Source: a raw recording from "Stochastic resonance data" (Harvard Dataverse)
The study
The authors patch-clamped isolated rabbit sinoatrial node (heart pacemaker) cells in perforated-patch current clamp, imaged calcium, and injected sine-wave or noise currents of different amplitudes to examine the role of stochastic resonance (noise helping a system respond to weak signals).

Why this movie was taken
It is one of forty calcium recordings in which white-noise current was applied; it was not chosen for what it shows and may be uneventful. Some recordings may be repeat trials on one cell. Top panel: calcium indicator fluorescence (dye not recorded), grey. Bottom panel: the same field as smoothed dF/F, black 0 to white 0.36, relative to each pixel's slowly varying 25th percentile; movement or focus shifts also show there. 500 frames, 40 ms each, 0 to 20 s; each averages 16 camera frames, binned 2x2, so faster events are blurred. No stimulus for 0-10 s (frames 1-250), the movie's own baseline; 62.5 pA white noise through the pipette for 10-20 s (frames 251-500). Frame rate (400/s) and stimulus timing are assumed, as this recording has no voltage trace. No drug listed; pixel size unknown. Other cells or debris may be in view; straight steps or a fine grid are probably camera artefacts.

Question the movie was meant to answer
Does the cell's calcium activity differ between the baseline and the noise period, and if so how and where?

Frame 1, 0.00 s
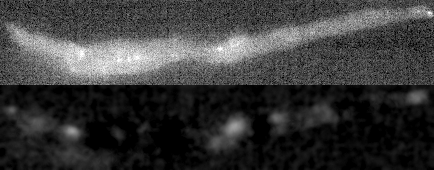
This is an isolated rabbit sinoatrial node cell, a long, thin pacemaker myocyte with a broad body, a narrow waist with a swelling beside it, and a slender tapering arm; two cells joined at the waist cannot be excluded. In such cells, known from other work, ryanodine receptors on the sarcoplasmic reticulum open in clusters during diastole and produce local calcium releases. The sodium-calcium exchanger extrudes this calcium, carrying inward current that, with HCN and calcium currents, helps drive the membrane to threshold. The action potential then opens L-type channels and triggers release throughout the cell, and SERCA refills the store. The experiment asks whether injected noise pushes a weakly active or silent membrane across threshold more often, turning local release into cell-wide transients.

At this unstimulated moment the cell is not in a cell-wide transient. Calcium is raised only in separate patches: strongest in the swelling beside the waist, with others in the broad body near its tapered end, along the slender arm and at its tip, while the tissue between stays near baseline. This fits several independent local releases, suggesting that the store is loaded and spontaneously leaky. One frame cannot show whether they are growing, spreading or fading, and without voltage, firing remains unknown.

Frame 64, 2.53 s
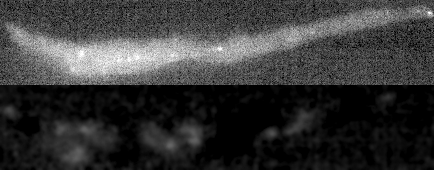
The cell keeps releasing calcium locally at changing sites, still without stimulus, and never has more than about a quarter of its area raised at once, so no cell-wide transient occurs. The first release in the swelling is brief, gone by 0.08 s, so it was not a fixed structure. The swelling then fires again at about 0.28, 0.72 and 1.52 s, each time as a rounded release around a persistent bright spot at its waist side. This recurrence suggests a preferred group of ryanodine receptor clusters that reload between discharges. At 1.52 s a separate focus fires at the body's waist end, and by 1.56–1.60 s raised calcium bridges the waist between them, consistent with two short waves meeting.

Elsewhere the taper releases at 0.44 s with a near-arm focus, the body at 0.84 s, and the arm's tip on its own schedule. The body patches of 0.84 and 1.28 s are separated by releases at other sites, so they look independent rather than one travelling wave. SERCA and the sodium-calcium exchanger probably clear each release. The cell outline holds steady, so contraction is an unlikely explanation for these patches.

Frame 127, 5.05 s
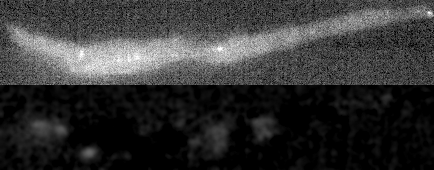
The unstimulated cell keeps releasing calcium locally, and the swelling beside the waist is a repeatedly active site. It fires as a rounded release around its bright spot at about 2.81, 3.69, 4.21 and 4.89 s, brightening raw fluorescence each time. The bright spot gains about as much absolute fluorescence as its surround, so its dim centre in dF/F reflects its high resting fluorescence, not a lack of calcium. Between these discharges the swelling's arm-side edge releases separately, at 3.29–3.37 s, and by 4.65 s calcium spans the swelling and near arm, strongest on the arm side. Either short waves or neighbouring ryanodine receptor groups firing separately could produce this.

The other regions also discharge. The body produces a compact, strong release at 3.61 s, and the taper a larger one at 4.89–4.93 s, its strongest so far, brightest along its upper margin and then diffuse by 4.97 s. Small releases in the swelling and body accompany it, but less than a third of the cell is raised. The arm tip is active from 3.3 to 4.9 s. Activity stays regional, without the synchronous rise expected from an action potential.

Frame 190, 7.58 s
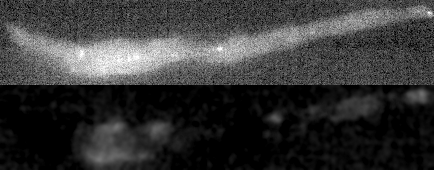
Large-scale local release now appears in the broad body, still without stimulus. A focus at 6.21 s grows by 6.29–6.33 s into a strong, wide release that shifts slightly toward the waist and brightens raw fluorescence; it has faded by about 6.41 s. A second begins at the body's waist end at 7.29 s and lies farther toward the taper by 7.49 s, about 1.2 s after the first, fading by 7.58 s. Growth and displacement within successive frames favour short waves, with ryanodine receptor clusters recruiting their neighbours; at 7.41–7.45 s the two foci coexist, so the second could also be two releases. Partial store refilling may explain why it is weaker.

The taper fires at 5.69 s, and the swelling around its bright spot at 5.45, 6.13 and most strongly at 6.85 s, after an earlier focus at the waist. The arm release at 5.93 s does not continue the swelling's 5.45 s release, because nothing links them in between. At 7.13 s the cell is quiet nearly everywhere. Even the largest body release raises only about 40% of the cell, so regions remain poorly synchronised, with no cell-wide transient.

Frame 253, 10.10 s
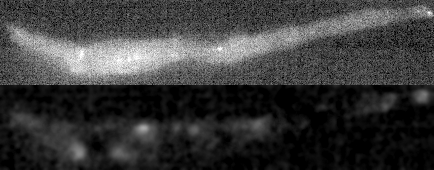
The unstimulated cell continues to alternate between release sites to the end of baseline. At 7.94 s the taper, waist, swelling and a near-arm focus release together, raising about a quarter of the cell. The swelling fires again around its bright spot at 8.46 s. At 9.18 s a focus on its arm side precedes broad calcium in the swelling by 9.22 s and weaker calcium toward the body's waist end by 9.30 s, suggesting a short wave into the waist, though separate releases remain possible. The taper then discharges at 9.26–9.30 s, as it has before, and has faded by about 9.42 s. The body patches at 9.70 s follow near-quiet in the taper, so they are probably a new release rather than the same wave arriving. The haze beyond the taper's edge is probably out-of-focus light.

The arm tip flickers on its own schedule, strongest at 8.94 s. At 10.10 s, about 0.1 s into the assumed noise period, calcium is still patchy, which is too early to judge the noise. No frame of the whole baseline shows more than about 40% of the cell raised: frequent release, but without cell-wide synchrony.

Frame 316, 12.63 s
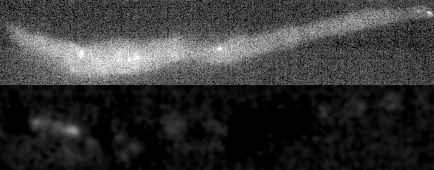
In the first 2.5 s of the assumed noise period the cell begins to act in a coordinated way. The body fires strongly at 10.14–10.18 s, still a regional event. At 10.58–10.62 s a weak rise covers about half the cell, from taper to distal arm. At 11.42–11.46 s fluorescence then falls below its own baseline in every region, a simultaneous drop never seen before stimulation. At 11.70 s the waist releases strongly, with weaker calcium along the arm.

The swelling fires at 12.02 s from its arm side, followed within 40 ms by a weak rise over about half the cell; the body then exceeds the dF/F scale at 12.10–12.14 s, spreading slightly toward the waist, and is fading by 12.18 s. At 12.34 s a broader rise reaches all six regions, about 73% of the cell, strongest at the waist. The cell is quiet again by 12.59 s, and a streak on the taper's upper margin at 12.63 s could be subsurface release or edge movement.

One diffusive calcium wave would probably be too slow to join these regions within 40–80 ms. Shared membrane depolarisation is likelier, with hyperpolarising noise a plausible cause of the shared drop. Voltage is not shown, so action potentials and subthreshold depolarisation cannot be separated.

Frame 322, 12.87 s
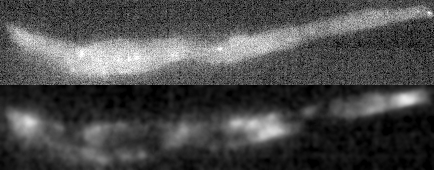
The cell now produces a stronger near-synchronous calcium rise, about 2.9 s into the assumed noise period. After small releases in the taper, its junction with the body and the arm tip at 12.67–12.75 s, the cell is nearly quiet at 12.79 s. The distal arm then releases strongly just short of its tip at 12.83 s, with weak calcium at the waist, swelling, body and taper. By 12.87 s about three quarters of the cell is raised: high in the outer taper, swelling and distal arm, moderate in the body and waist, and low in part of the mid-arm; raw fluorescence brightens too.

A single diffusive calcium wave would probably be too slow to join such distant regions in about 80 ms. Membrane depolarisation opening calcium channels is more likely, and the stronger signal along the body's margins fits entry and release near the membrane. The dark gap in the mid-arm and the modest amplitude leave open whether this was a full action potential or a subthreshold depolarisation; Cav1.3 channels can open in the diastolic range in mouse cells (PMC5554211). The preceding distal-arm release may have added exchanger current, but it could also be the earliest visible part of the same response.

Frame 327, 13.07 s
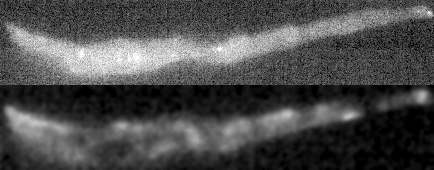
The cell clears one near-synchronous calcium rise, then produces a fuller one about 0.2 s later. Calcium stays high through 12.91 s, with a bright edge on the swelling's arm side, then falls everywhere, lingering longest at that edge until nearly the whole cell is at baseline at 12.99 s. SERCA and the exchanger probably drive this decline. At 13.03 s small releases appear in the swelling, arm and near the taper-body junction; by 13.07 s calcium is raised over almost 90% of the cell, and raw fluorescence brightens.

Local releases followed within 40 ms by a cell-wide rise fit exchanger current helping to depolarise the membrane, though noise current alone could do so, and the small releases may simply be the first sites to respond. The mid-arm, partly dark in the previous event, now responds strongly, while the distal arm is weaker than before; incomplete store refilling there may explain this. The taper's bright upper margin could include slight movement.

Nothing like this pair occurs in the 10 s before the assumed noise, when releases never raised more than about 40% of the cell. The short interval depends on the assumed frame rate.

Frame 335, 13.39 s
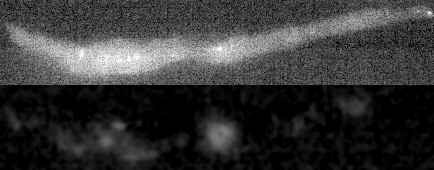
The cell completes its second near-synchronous rise and returns to local release. By 13.11 s calcium has filled in more evenly across the body and waist, and the taper's bright margin has given way to a broader signal. This fits calcium spreading inward from release near the membrane, and makes edge movement less likely. Calcium then falls to low, patchy levels by 13.23 s, probably through SERCA and the exchanger.

At 13.27 s separate releases appear in the taper, body, arm and near the distal tip, so some ryanodine receptor clusters can already fire again. No cell-wide rise follows in the sampled moments, perhaps because exchanger current stayed subthreshold or the membrane remained refractory. Instead, the swelling produces a strong, rounded release at 13.35 s around its persistent bright spot, brightening raw fluorescence. By 13.39 s it is dimmer and slightly broader, consistent with diffusion and uptake without a sustained wave. This site also released during baseline, so it need not be noise-driven.

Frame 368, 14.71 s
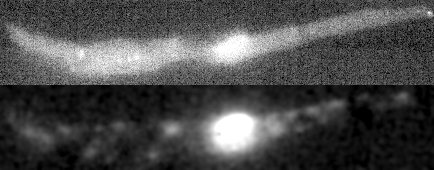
The swelling beside the waist ends this interval with its strongest release so far, after two weaker rises involving distant regions. Between 13.63 and 13.83 s the cell makes only small, scattered releases, and at 13.87 s fluorescence drops slightly below baseline in every region. From 13.95 s calcium then rises in the taper, swelling and arm; the taper leads, and by 14.07 s about half the cell is raised, with bright bands on the upper margins of the swelling and body. Another such rise, about 45% of the cell, comes at 14.39 s in the taper, body, waist and swelling. The simultaneous drop and rises fit the membrane moving first down and then up, probably with the injected noise.

Before the large discharge, small releases appear in the body's waist end and waist at 14.59–14.63 s, while the swelling is dark. A focus on its arm-side upper margin appears at 14.67 s, and by 14.71 s the swelling exceeds the dF/F scale and raw fluorescence brightens sharply. Its ryanodine receptor clusters probably recruited one another from a well-filled store within about 40–80 ms. Elsewhere there are only weak or moderate patches, so the release is still regional; its exchanger current could be depolarising the membrane.

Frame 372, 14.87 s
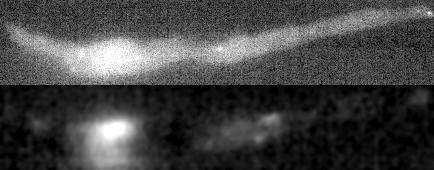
The swelling's strong release is followed within 40 ms by a weak calcium rise across most of the cell. At 14.75 s the swelling is still saturated and slightly larger toward its lower edge, while low to moderate calcium fills the taper, body, waist and near arm and a patch lies in the distal arm; part of the mid-arm stays dark. This strengthens the earlier suggestion of an early, weak action-potential response, probably aided by exchanger current from the swelling, though noise could also have supplied the depolarisation.

The swelling then clears within about 120 ms, probably through SERCA, the exchanger and diffusion, leaving faint calcium and small arm-side foci. Meanwhile a mid-body release appears at 14.79 s, intensifies by 14.83 s and shifts slightly toward the waist by 14.87 s, suggesting a short local wave. The waist never carries a bright front, so a wave from the swelling is unlikely; membrane-triggered calcium entry may have primed the body's ryanodine receptors, or its release was independent.

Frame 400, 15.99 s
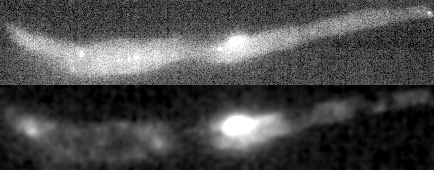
The swelling beside the waist fires another very strong release, about 1.25 s after its last peak, and this time a widespread rise comes first. The cell is almost silent at 15.79–15.83 s. At 15.91 s weak to moderate calcium appears in the taper, body, waist, swelling and arm, covering about half the cell. Only at 15.95 s does a bright focus ignite on the swelling's arm side, and by 15.99 s the swelling exceeds the dF/F scale, raw fluorescence brightens sharply and a weaker extension reaches the near arm. A shared membrane depolarisation therefore probably primed the swelling's ryanodine receptors, which then recruited one another from a reloaded store; at 14.67–14.71 s the swelling had led instead.

Earlier, the body's strong release fades to weak patches by 15.07 s, with small releases on the swelling's arm side at 15.07 s and around its bright spot at 15.27 s. At 15.59 s about two thirds of the cell is raised, including taper, body and swelling but with a dark gap in the arm; this is a widespread rise, and it has vanished by 15.71 s. These discharges evidently left the swelling enough stored calcium for 15.99 s. Noise current is a likely source of the shared depolarisations, but voltage is not shown.

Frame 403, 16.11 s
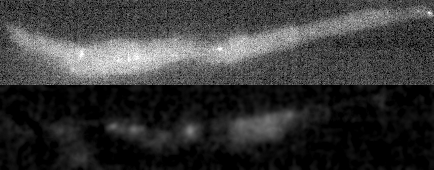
The cell clears the swelling's very strong release within about 120 ms, and the weak calcium rise elsewhere ends even sooner. At 16.03 s the saturated core has shrunk, while a brief, bright focus appears on the swelling's upper, arm-side margin, probably ryanodine receptor clusters recruited late by calcium from the core. By 16.07 s the calcium is moderate and diffuse, and by 16.11 s only a low residue remains, mostly on the arm side. Diffusion, SERCA and the exchanger probably share this removal.

Calcium in the taper and body is already falling by 16.03 s and mostly gone by 16.07 s. The body's rise therefore peaked no later than about 15.99 s, without a front crossing the waist. This fits a shared brief depolarisation better than a wave from the swelling, but does not show whether noise caused it.

At 16.11 s small separate releases appear in the body and at the waist, so some clusters there are already releasable.

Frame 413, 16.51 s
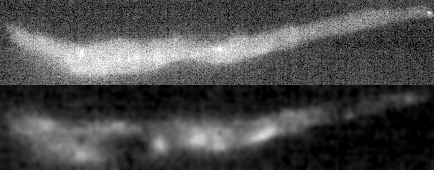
The cell goes from scattered local release to another near-synchronous calcium rise, about 0.5 s after the swelling's last strong discharge. The waist-side release strengthens at 16.19 s, then spreads weakly and fades. Between 16.23 and 16.39 s the rest of the cell is quiet apart from small releases in the arm, taper and body.

By 16.43 s separate patches appear in the taper, body, waist, swelling and arm. By 16.51 s they have merged into stronger calcium along most of the cell, and raw fluorescence brightens. This near-simultaneous onset at distant sites favours an action potential opening L-type channels, with ryanodine receptor release then filling in between sites; exchanger current from the preceding releases, or noise, could have supplied the trigger.

This time the waist takes part and the swelling does not dominate, perhaps because its store is only partly refilled. Part of the mid-body stays dark, possibly because its clusters are still refractory.

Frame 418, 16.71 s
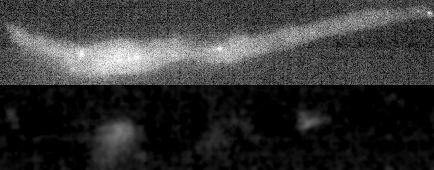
The body turns the fading near-synchronous rise into its own strong release. At 16.55 s, as calcium falls elsewhere, a focus erupts near the body's upper margin, where a band of calcium already lay at 16.51 s. By 16.59 s it exceeds the dF/F scale, has grown across the body and slightly toward the waist, and raw fluorescence brightens broadly. Ryanodine receptor clusters probably recruited one another after membrane-triggered calcium primed them; a late, independent release is the alternative. A body release also followed the weak rise at 14.75 s, favouring priming.

The release enters the edge of the previously dark mid-body, so refractory clusters are a less convincing explanation there; late recruitment also fits. It dims through 16.71 s to a diffuse residue, probably through diffusion, SERCA and the exchanger, without a wave crossing the waist.

The distal arm clears first, whereas the mid-arm keeps a shrinking patch, suggesting prolonged or repeated local release. Noise's contribution remains unresolved.

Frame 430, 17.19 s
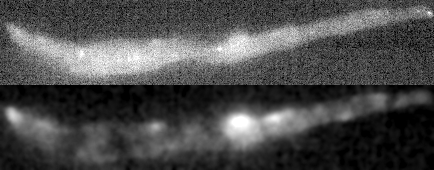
The cell now produces two more calcium rises involving distant regions, at 16.87 and 17.19 s. After small arm releases at 16.79 s, the first raises about half the cell: the taper-body junction, body, swelling and mid-arm, leaving gaps and sparing the distal arm. It shrinks by 16.95 s to patches in the body and arm, and most of the cell is quiet at 17.03 s. Arm releases lead at 17.11–17.15 s, then calcium rises almost end to end, including the waist, by 17.19 s. With the 16.51 s event, the spacing is about 0.3–0.4 s, which fits repeated membrane depolarisations; whether each reached an action potential is unknown, and the first was too patchy to look like a full one.

The swelling responds in different parts: around its bright spot at 16.87 s, then on its arm side, where a focus at 17.15 s grows to exceed the dF/F scale at 17.19 s. Arm-side clusters largely spared at 16.87 s may have kept fuller stores. A brief focus near there at 17.03 s had faded by 17.11 s, so it did not simply grow into this release. The body stays moderate, perhaps still refilling after 16.59 s. No such widespread rises occurred before the assumed noise, which makes noise a likely contributor.

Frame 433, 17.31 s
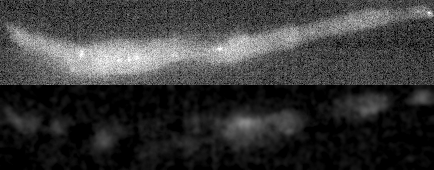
The cell clears its near-synchronous rise within about 120 ms, with the swelling beside the waist again the last region to show strong calcium. Taper, body and arm are already dimmer at 17.23 s, while the swelling's saturated core persists and extends slightly toward the waist and its bright spot. That probably reflects diffusion plus some late ryanodine receptor recruitment, but no front enters the body. The core then falls steeply by 17.27 s and leaves a low residue by 17.31 s, as SERCA, the exchanger and diffusion remove calcium.

This time the body adds no strong late release, only a small focus near the taper that lingers at 17.31 s. Membrane-triggered calcium therefore does not always ignite it, possibly because its store is still refilling after 16.59 s.

Meanwhile the arm tip brightens at 17.27 s and a distal-arm patch strengthens by 17.31 s, so local release is resuming there while the swelling is still recovering. The noise's role remains unresolved.

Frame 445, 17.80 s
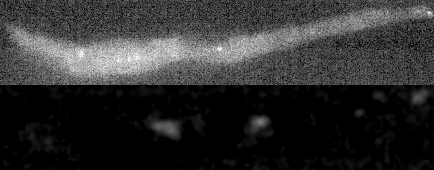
The cell drops back to regional release and then to near silence, with no near-synchronous rise in the 0.6 s after 17.19 s although the assumed noise continues. The last residue gives way to weak, scattered patches in the body, swelling and arm by 17.47 s. Near-quiet follows at 17.56 s, apart from foci in the near and distal arm. The earlier 0.3–0.4 s spacing therefore looks like a short run rather than a steady rhythm.

At 17.60–17.64 s the swelling fires around its bright spot, and raw fluorescence brightens. That release is gone by 17.68 s, while the distal arm releases, and a small focus appears on the swelling's arm side at 17.72 s. At 17.76 s virtually every site is silent, and fluorescence lies about 5–9% below its own baseline in all regions. New foci in the body's waist-side end and near arm at 17.80 s thus follow a gap, so they are separate releases rather than a wave travelling from the swelling. A simultaneous fall along the whole cell is hard to explain by local depletion alone; membrane hyperpolarisation, probably by the noise current, reducing calcium entry and favouring exchanger extrusion would fit.

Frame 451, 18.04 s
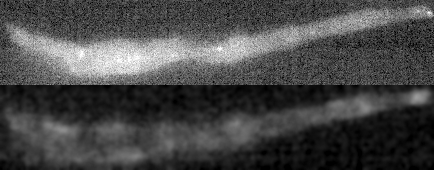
The cell now produces its fullest near-synchronous rise so far, about 0.65 s after the last. Within 40 ms of the small releases at 17.80 s, calcium rises in the taper, waist, swelling, distal arm and tip, too widely for one diffusive wave. Membrane depolarisation opening calcium channels is the likelier cause, and this event covers the whole cell, so it is among the best candidates for a true action potential. Exchanger current from those small releases may have helped, though noise current could have supplied the depolarisation alone.

The initial gaps then fill locally. The mid-arm is recruited by 17.88 s and peaks at 17.92 s, while the dark mid-body shrinks largely from its waist side and has mostly filled by 17.96 s. In the swelling, early bright margins give way to a fuller signal. This fits ryanodine receptor release spreading inward and between clusters after membrane triggering, perhaps from stores refilled during the longer pause. By 18.04 s calcium has fallen to less than half its peak but is still modestly raised almost end to end, as SERCA and the exchanger probably remove it, with the tip brightening again.

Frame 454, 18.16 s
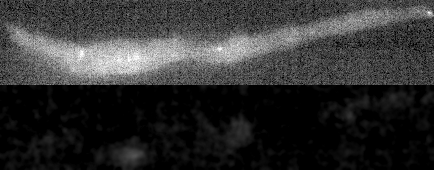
The cell finishes clearing its fullest near-synchronous rise and is close to baseline along most of its length by 18.16 s. SERCA and the exchanger probably remove the calcium, but unevenly: the mid-arm is dark by 18.12 s, while the distal arm and tip hold weak patches a little longer, suggesting late release there.

A brief local release interrupts this decline. At 18.08 s a compact focus brightens at the inner end of a band along the upper margin of the taper-body junction, then is faint and diffuse by 18.12 s. A few ryanodine receptor clusters probably fired late, without enough releasable neighbours to sustain a wave.

At 18.16 s a small patch near the body's lower margin stands out where calcium had lingered, probably renewed release. The cell thus passes through near-quiet despite the continuing assumed noise.

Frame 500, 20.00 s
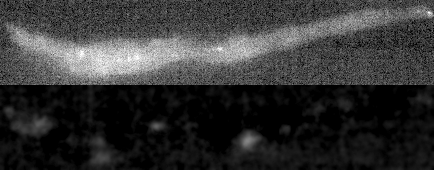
The cell ends the recording mainly with regional calcium release, despite the assumed noise continuing. Weak rises in several distant regions still occur, at 18.36–18.40 s in the taper, swelling and arm, and again at 19.32 and 19.88 s, but none raises more than about 40% of the cell. At 18.76 s only the waist and the swelling's upper margin release appreciably, while most of the body is silent.

After scattered calcium in the body and arm at 19.32 s, the body fills broadly at 19.36 s and exceeds the dF/F scale from 19.40 to 19.48 s, brightening raw fluorescence strongly. Its centre moves toward the taper before it clears by about 19.60 s, so ryanodine receptor clusters probably recruited one another as a short wave from a reloaded store. The outer taper and the swelling with adjoining waist release at 19.68–19.72 s, the waist again at 19.88 s and the tip at 19.92 s; small patches remain at 20.00 s.

The last 2 s are therefore less synchronous than the preceding 6 s, though the body release is larger than any in baseline. The response to noise seems to wane, perhaps because of the current's own fluctuations or the state of the stores.

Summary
This rabbit sinoatrial node cell keeps its sarcoplasmic reticulum releasing calcium locally throughout. Ryanodine receptor clusters probably fire, recruit neighbours where stores are loaded, then fall quiet while SERCA and the sodium-calcium exchanger clear calcium. During baseline, releases moved among the swelling (about fifteen around its bright spot, strongest at 6.85 s), body (3.61, 6.33 and 7.49 s) and taper (4.93 and 9.30 s), with arm and tip on their own schedules; no frame had more than about 40% of the cell raised. Under the assumed noise, distant regions rose together: about half to three quarters of the cell at 12.10, 12.34, 12.87, 14.07, 15.59, 15.99 and 16.87 s, 80–90% at 14.75, 16.51 and 17.19 s, and nearly all at 13.11 and 17.92–17.96 s. Shared membrane depolarisation opening calcium channels best explains these rises, but without voltage, action potentials and subthreshold depolarisations cannot be separated. Very strong regional releases also occurred: the swelling at 14.75 and 15.99 s, the body at 12.10, 14.83, 16.59 and 19.44 s.

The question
Yes: calcium activity differs, mainly in synchrony and along the whole cell. With every frame counted, baseline has no rise reaching half the cell and the noise period has about a dozen, from 12.1 to 18.0 s. The mean pairwise correlation between regions rises from about 0.13 to 0.65. Local release sites stay the same, but the largest swelling and body releases come only with noise. All regions also drop together at 11.42–11.46, 13.87, 15.83 and 17.76 s, which never happens in baseline. In recording 609, apparently the same cell given 50 pA, widespread rises again appear only under noise, and the whole-cell signals of the two noise periods correlate at 0.69 with a 40 ms lag (at most 0.27 when time-shifted; 0.19 in baseline). Even the dips coincide. Both trials therefore probably received the same noise waveform, and calcium followed it; the waveform itself is not shown. The effect is uneven: the first clear widespread rise takes 2 s, and the last 2 s are again mostly regional. One recording cannot show whether an optimal noise level exists, so stochastic resonance itself is untested here.

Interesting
First, the swelling repeatedly releases around a persistent bright spot, roughly every 0.3–1.3 s in baseline, and separately on its arm side. Dense ryanodine receptor clusters or a larger store could make it a preferred site. I am confident of the recurrence, not the cause; immunolabel the same cell for receptors and SERCA.

Second, strong regional release can follow a weak widespread rise by 40–80 ms: the body after 12.06, 14.75 and 16.51 s and the swelling after 15.91 s, but the swelling led at 14.67–14.71 s, and the body did not ignite after 17.19 s. Membrane-triggered entry may prime clusters when stores are full. Confidence is moderate; apply brief depolarisations after varied pauses while imaging store calcium.

Third, the widespread rises vary from patchy to complete, whereas a spontaneously beating cell (recording 610) repeats nearly complete transients. The patchy ones may be subthreshold; Cav1.3 channels open in the diastolic range in mouse cells (PMC5554211). Confidence is low; compare each rise with voltage, and repeat with a Cav1.3 or exchanger blocker to see whether the preceding small releases (12.83, 13.03 and 17.80 s) matter.

